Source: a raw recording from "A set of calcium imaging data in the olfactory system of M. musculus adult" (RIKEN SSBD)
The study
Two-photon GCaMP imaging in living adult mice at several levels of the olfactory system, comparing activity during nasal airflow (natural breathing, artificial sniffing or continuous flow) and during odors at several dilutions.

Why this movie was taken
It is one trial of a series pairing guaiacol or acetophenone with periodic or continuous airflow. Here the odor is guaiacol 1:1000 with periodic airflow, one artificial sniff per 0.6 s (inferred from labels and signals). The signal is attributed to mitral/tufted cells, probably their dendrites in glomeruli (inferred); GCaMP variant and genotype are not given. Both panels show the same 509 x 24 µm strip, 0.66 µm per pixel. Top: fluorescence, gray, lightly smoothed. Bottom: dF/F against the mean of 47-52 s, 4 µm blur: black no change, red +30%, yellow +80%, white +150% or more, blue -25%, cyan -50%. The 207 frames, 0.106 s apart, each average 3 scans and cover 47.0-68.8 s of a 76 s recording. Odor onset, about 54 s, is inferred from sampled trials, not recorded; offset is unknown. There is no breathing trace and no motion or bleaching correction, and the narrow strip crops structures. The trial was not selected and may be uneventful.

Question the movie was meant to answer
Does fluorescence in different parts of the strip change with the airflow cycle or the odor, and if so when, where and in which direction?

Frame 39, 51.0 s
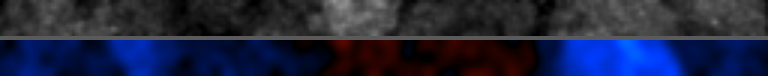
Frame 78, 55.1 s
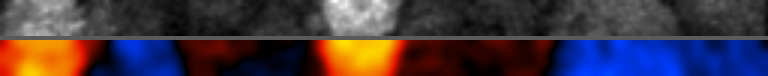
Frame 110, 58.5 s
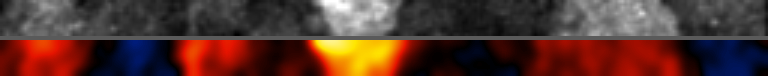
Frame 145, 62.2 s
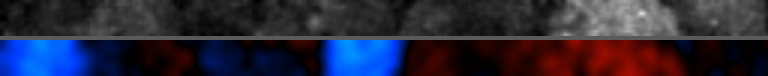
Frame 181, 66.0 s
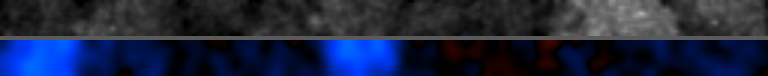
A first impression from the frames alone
Slow edge compartment integrates across sniffs while its tuft resets every sniff. Seen: a patch about 20 µm wide remains strongly raised between pulses, with a centre that looks brighter at 58.1-60.0 s than at 56.3 s, while adjacent tuft tissue returns near its mean. After odor it empties over about a second and ends near its mean, not about 30% below it like the tuft. Note 7 reported the slow clearance; the build-up with time in odor and the escape from depression are additional. Inference: it behaves as an integrator of odor time, as expected of a cell with slow calcium clearance or persistent firing, such as an external tufted or other juxtaglomerular cell.

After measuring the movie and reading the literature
A slow spot beside a fast smell-responding glomerulus
In all three guaiacol recordings of one field in a mouse olfactory bulb, a spot about 14 µm wide at the edge of a glomerulus keeps more and more of its calcium signal between sniffs and fades over about a second afterwards, while the rest of the glomerulus falls back after every sniff.

The mid-strip glomerulus responds to guaiacol with a large pulse at every artificial sniff and, after adaptation, falls back close to its resting level between pulses. A small spot at its left border, cut by the strip edge, does something else. Its fluorescence between sniffs climbs from about 1.6 to 2.1-2.3 times rest while the tuft's troughs fall. After the last pulse it fades with a time constant of 0.55-0.71 s, or about 1 s in the sliver beyond the tuft, against 0.25 s in the tuft. It is 13-15 µm wide, close to the size of one cell.

All six movies show the same field. The slow spot appears in 3 of 3 guaiacol trials, and the slow tail is missing in 3 of 3 acetophenone trials, although that odor's response had largely adapted before offset. This is one structure seen repeatedly, with no count across cells or mice.

Three readings fail or stay open. The spot does not escape post-odor depression: its core settles at 0.55-0.66 of rest, and the sliver is as dark as background at rest, so it could not show a decrease. My own first conclusion, that decay slows during the odor, also failed: core losses hardly change, matched-brightness decay slows in only 1 of 3 trials, and light from the bright tuft can explain the fast early decay at the edge. Integration of odor duration cannot be tested with one duration.

What survives is the slow tail and a late build-up. Edge peaks do not rise from the first to the second sniff but are higher later, in 3 of 3; a fixed slow filter of equal pulses should gain most at the start. A ramped model fits the edge better in 3 of 3, but not the core in trial 21. In trial 21 blocks in and near another glomerulus had larger residual fractions.

Could processing make this? Averaging three scans blurs 0.1 s, not 1 s. Smoothing and scatter mix in tuft signal, which is fast. Dividing by a dark baseline exaggerates the sliver. Cropping hides the structure's shape.

The likely biology, inferred, is one tufted or other juxtaglomerular cell or neurite with a late-building sustained response. The border position fits PMC3578271. The nearest known result, PMC8059884, reports facilitating rises, tonic build-up and slow offsets for whole glomeruli. New is only their pairing, within one glomerulus, with a resetting tuft. The source paper was not accessible.

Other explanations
1. Fixed slow calcium clearance that simply sums equal pulses, about 0.22. For: tau near 1 s must sum at 0.6 s intervals; core decay does not slow convincingly. Against: it predicts the largest gain at the first sniffs, whereas edge peaks do not rise from sniff 1 to 2 in 3 of 3 and rise later. If its drive also facilitates, it merges with the best explanation.
2. Calcium indicator saturation lengthening late decays, about 0.05. Core peaks are nearly flat at about 3.1 F0, but the matched-brightness test shows no consistent slowing, and saturation would not explain a 1 s tail at low fluorescence.
3. Slow neuropil, interneurons or a neighboring glomerulus beyond the strip or out of plane, about 0.10. For: cut by the border. Against: 13-15 µm profile.
4. Motion, focus or processing artefact, about 0.03. Tuft bleed explains the early fast part but not the slow tail: the tuft and its lower left border clear fast.

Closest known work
Nearest, PMC8059884 (opened): glutamate signals onto mitral/tufted dendrites under artificial inhalation include prolonged increases returning slowly after offset, slow facilitating rises, and recruitment over repeated inhalations with a growing tonic component. Same dynamics; differs because they are described for whole glomeruli. Left as new: a building, slowly clearing spot beside a resetting, adapting tuft in one glomerulus.
PMC6597857 (opened): inhalation-linked dynamics differ among sister tufted cells of one glomerulus; single-inhalation averages, not build-up over sniffs, in the passages read.
PMC5890244 (opened): temporally diverse spiking in sister mitral/tufted cells; no imaging patch or build-up in the passages read.
PMC3578271 (opened): about 80% of responding juxtaglomerular cells lie within 20 µm of the glomerular border; fits the position, no sniff build-up in the passages read.
PMC12044044 (not opened, abstract opening): NMDA amplification in CCK tufted cells with long-lasting feedforward excitation; candidate mechanism.
PMC4684409 (not opened, abstract opening): persistent firing in accessory-bulb mitral cells; different cell.

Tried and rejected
Decay slowing within the odor: withdrawn; core losses do not change consistently, matched-brightness rates slow in 1 of 3, and tuft bleed can produce the early edge decay. Duplicate frames: none. Drift or focus: landmarks do not follow the patch. Display clipping: gray peaks only; dF/F clips in 2.5% or fewer of core samples. Round body at x316, y21 as source: rises only about 20-35% with no clear slow tail. Small bright spot at x343, y7: tau 0.29-0.32 s, near the tuft. Single slow exponential driven by the tuft: poor fit. Escape from depression: rejected for the core, untestable for the edge.

